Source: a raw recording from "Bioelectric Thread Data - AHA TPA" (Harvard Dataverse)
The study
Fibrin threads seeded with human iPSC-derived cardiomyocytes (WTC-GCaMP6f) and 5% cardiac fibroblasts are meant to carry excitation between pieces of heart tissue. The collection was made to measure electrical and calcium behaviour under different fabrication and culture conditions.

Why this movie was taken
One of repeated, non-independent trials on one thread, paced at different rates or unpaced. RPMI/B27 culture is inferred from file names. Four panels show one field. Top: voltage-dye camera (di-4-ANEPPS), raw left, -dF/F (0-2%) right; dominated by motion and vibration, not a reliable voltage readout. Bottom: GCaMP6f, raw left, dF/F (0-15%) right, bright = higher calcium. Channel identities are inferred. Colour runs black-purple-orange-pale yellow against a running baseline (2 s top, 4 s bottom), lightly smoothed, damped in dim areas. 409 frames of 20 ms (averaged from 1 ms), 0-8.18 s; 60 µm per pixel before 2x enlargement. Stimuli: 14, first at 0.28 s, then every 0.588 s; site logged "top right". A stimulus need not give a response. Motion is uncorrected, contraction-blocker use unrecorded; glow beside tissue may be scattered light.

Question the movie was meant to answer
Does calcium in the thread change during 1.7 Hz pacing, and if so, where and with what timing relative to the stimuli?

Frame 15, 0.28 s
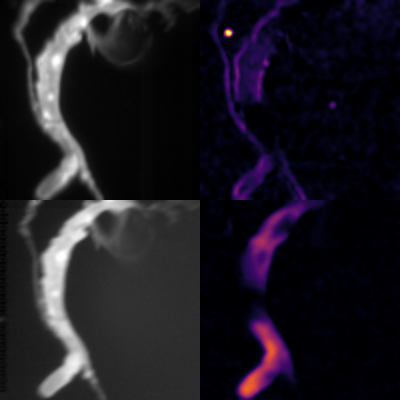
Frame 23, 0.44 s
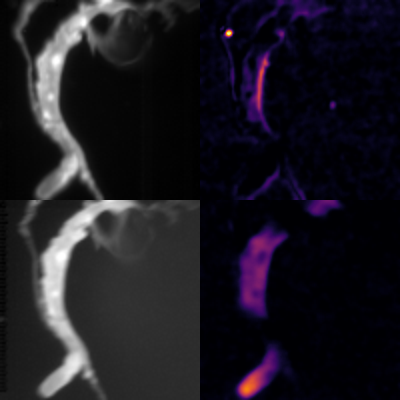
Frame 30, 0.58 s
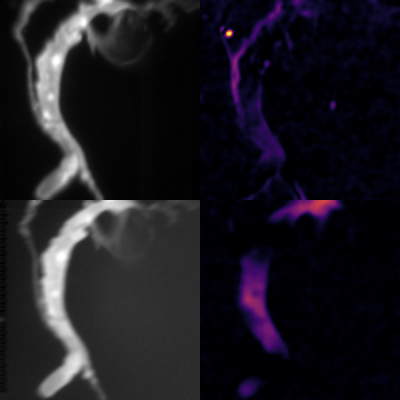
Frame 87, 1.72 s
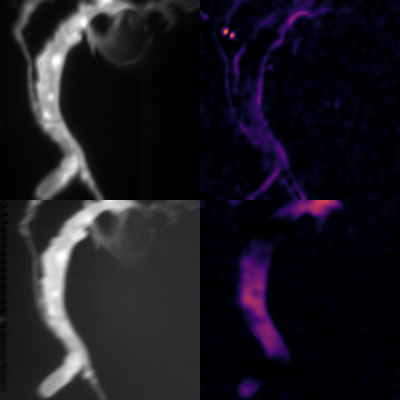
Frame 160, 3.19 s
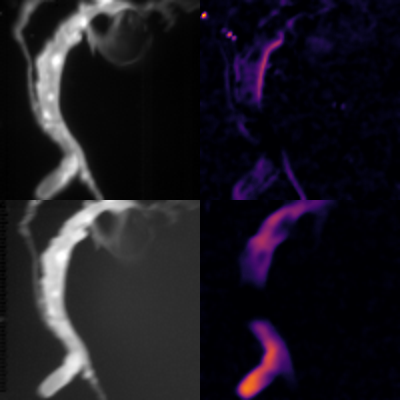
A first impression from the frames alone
A full-width dye-channel signal runs ahead of the calcium wave and may contain real depolarization. The dye channel is dominated by edge motion, but it also shows a diffuse signal filling the tissue width that recurs each beat. In the stub it is present at 0.68 s, when calcium has reached only the junction and the stub is still at baseline. It is also well developed at 1.86, 3.03, 4.19, 5.37 and 6.54 s, when stub calcium is only beginning, and it shrinks to edge lines by 2.09 s, when stub calcium is strong. In the bend, the lower limit of the fill lies slightly ahead of the calcium front (0.28, 0.92, 3.19 s), by several tenths of a millimetre by eye. Known excitation-contraction coupling puts depolarization before GCaMP6f rise, whereas local contraction should follow it. The lead is therefore harder to explain by local shortening, although pulling by upstream tissue that is already contracting could still do it.

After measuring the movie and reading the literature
Voltage wave slightly precedes calcium wave in thread
In one thread of beating human heart cells, a faint dimming in the voltage-dye camera runs with and slightly ahead of the calcium wave, and its first part is probably genuine electrical activation although no recording here can prove it.

The decisive tests, blocking contraction or recording two emission bands, cannot be run on these files, so voltage as the cause is inferred. A fit to the whole waveform also went against a clean voltage reading: in the unpaced beats an inverted, delayed copy of calcium fits better than an upright lead in 8 of 12 window-beats, and at 1.7 Hz the two cannot be told apart. What survives concerns the upstroke only.

The signal itself is real. Working from the raw grey panel, the interior dye changes by 0.19-0.32% each cycle in all six windows, above every wrong folding period. It survives affine correction, and in the unpaced beats an added defocus term. Its half-rise precedes calcium's in 63 of 63 site-beats here, and in all site-beats of three other paced movies. Both waves travel at about 8.6 mm/s. The fill is clear across mid and neck, and patchier in the stub and upper thread. The first reader overstated five of six early stub frames, where calcium was already about half risen.

Di-4-ANEPPS dims on depolarization in its long-wavelength band (established knowledge). In both unpaced beats the dye steps up from a flat baseline during the earliest calcium rise, before any undershoot, including at both wave origins, where nothing upstream could pull. In one beat the wave stalls for about 0.4 s. Neck and stub were displaced during the wait about as much as at activation, yet the dye there stayed within 0.02% until local activation. At 2 Hz the stub's dye response was larger on all 8 responding intervals than on all 7 silent ones. I put a true depolarization upstroke at about 0.85.

How early is it? The half-rise lead of about 100 ms mostly reflects slow calcium and indicator kinetics (inference). Extrapolated feet give 9-35 ms, positive in 12 of 12 regions but close to the 20 ms frame. A plain threshold put dye first in only 1 of 12 and later in 7; matching calcium noise to dye reversed this in 12 of 12. Onset order is therefore probable, not proven.

Could processing make it? Colour clipping and its running baseline exaggerate the contrast but are absent from the raw panel. The change is only about 0.1-0.45 grey levels per pixel, so it depends on averaging many pixels; passive regions averaged likewise do not show it. Twenty-millisecond averaging limits timing, and the cameras align to about one frame. The 1 ms source was not available to me.

The nearest opened paper, PMC10952556, already says upstrokes survive motion while repolarization does not. What is left is this single thread and one stalled beat. All six movies show the same preparation.

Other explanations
LOCAL CONTRACTION, AXIAL DENSITY OR OUT-OF-PLANE CHANGE (0.08 for the upstroke; likely for the late phase). For: best whole-waveform fit is inverted calcium lagging in 8/12 unpaced window-beats; undershoot after the calcium peak; the fits cannot see depth. Against for the upstroke: initial step has the opposite sign and comes during the earliest calcium rise; defocus term does not remove it.

UPSTREAM PULL / PRE-STRETCH (0.05). For: small 0.02-0.05% pre-arrival shift in neck and stub. Against: full step at both origins; little dye change in the stall despite comparable displacement. One stalled beat only.

GCaMP BLEED-THROUGH (0.02 for the upstroke). Should be inverted calcium at zero lag; wrong sign for the step. May add to the undershoot.

STIMULUS ARTEFACT: excluded by unpaced beats (2/2) and by the non-responding intervals at 2 Hz.

CAMERA DELAY: half-rise leads are far larger than the one-frame alignment, but the 9-35 ms foot leads are not much larger than one 20 ms frame, so a sub-frame offset could shift those.

DISPLAY OR AVERAGING: see full report.

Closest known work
NEAREST, opened: PMC10952556 (passages), review of mapping contracting hearts: upstrokes and activation maps minimally affected by motion, repolarization distorted. Same pattern here; differs in being whole hearts. Left as new: only its application to this thread and GCaMP6f.

PMC13710728 (passages opened): iPSC engineered heart tissue, RH-237/Rhod-2 with blebbistatin; AP-Ca upstroke latency 7.7 ms, about 39 cm/s. Same: voltage before calcium across tissue. Differs: faster, blocked contraction; its latency is nearer our 9-35 ms foot lead than the half-rise lead.

PMC6004416 (passages opened): stem-cell cardiomyocytes on fibrin microthreads, calcium conduction 3.7-24 cm/s; no voltage in passages read.

PMC9830584 (passages opened): sequential voltage and calcium in iPSC monolayers.

PMC7264405, PMC6224482, PMC6754438: search abstracts only, not opened.

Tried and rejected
Against or uninformative: whole-waveform correlation did not favour upright voltage. Plain 3-sd onset did not show dye first (earlier 1/12, tied 4, later 7). Action potential duration rejected because the late phase is contaminated. Maximum-slope timing gave leads of 20-140 ms, and derivative correlation was unstable at 1 Hz. The 10% onset failed in neck of 000 and mid of 003 (drift); its 45-90 ms values are relative to peak and not true onset leads. Centreline outliers: -99 ms at 5.76 mm in 000 and -39 ms at 0.72 mm in the main movie. Low window in 000 straddles the stall (0.10% dye). Bend and mid per-stimulus test at 2 Hz uninformative because windows overlapped. Fitted divergence in the low window reached 0.55-0.77%, larger than its dye signal, so motion is not excluded there.

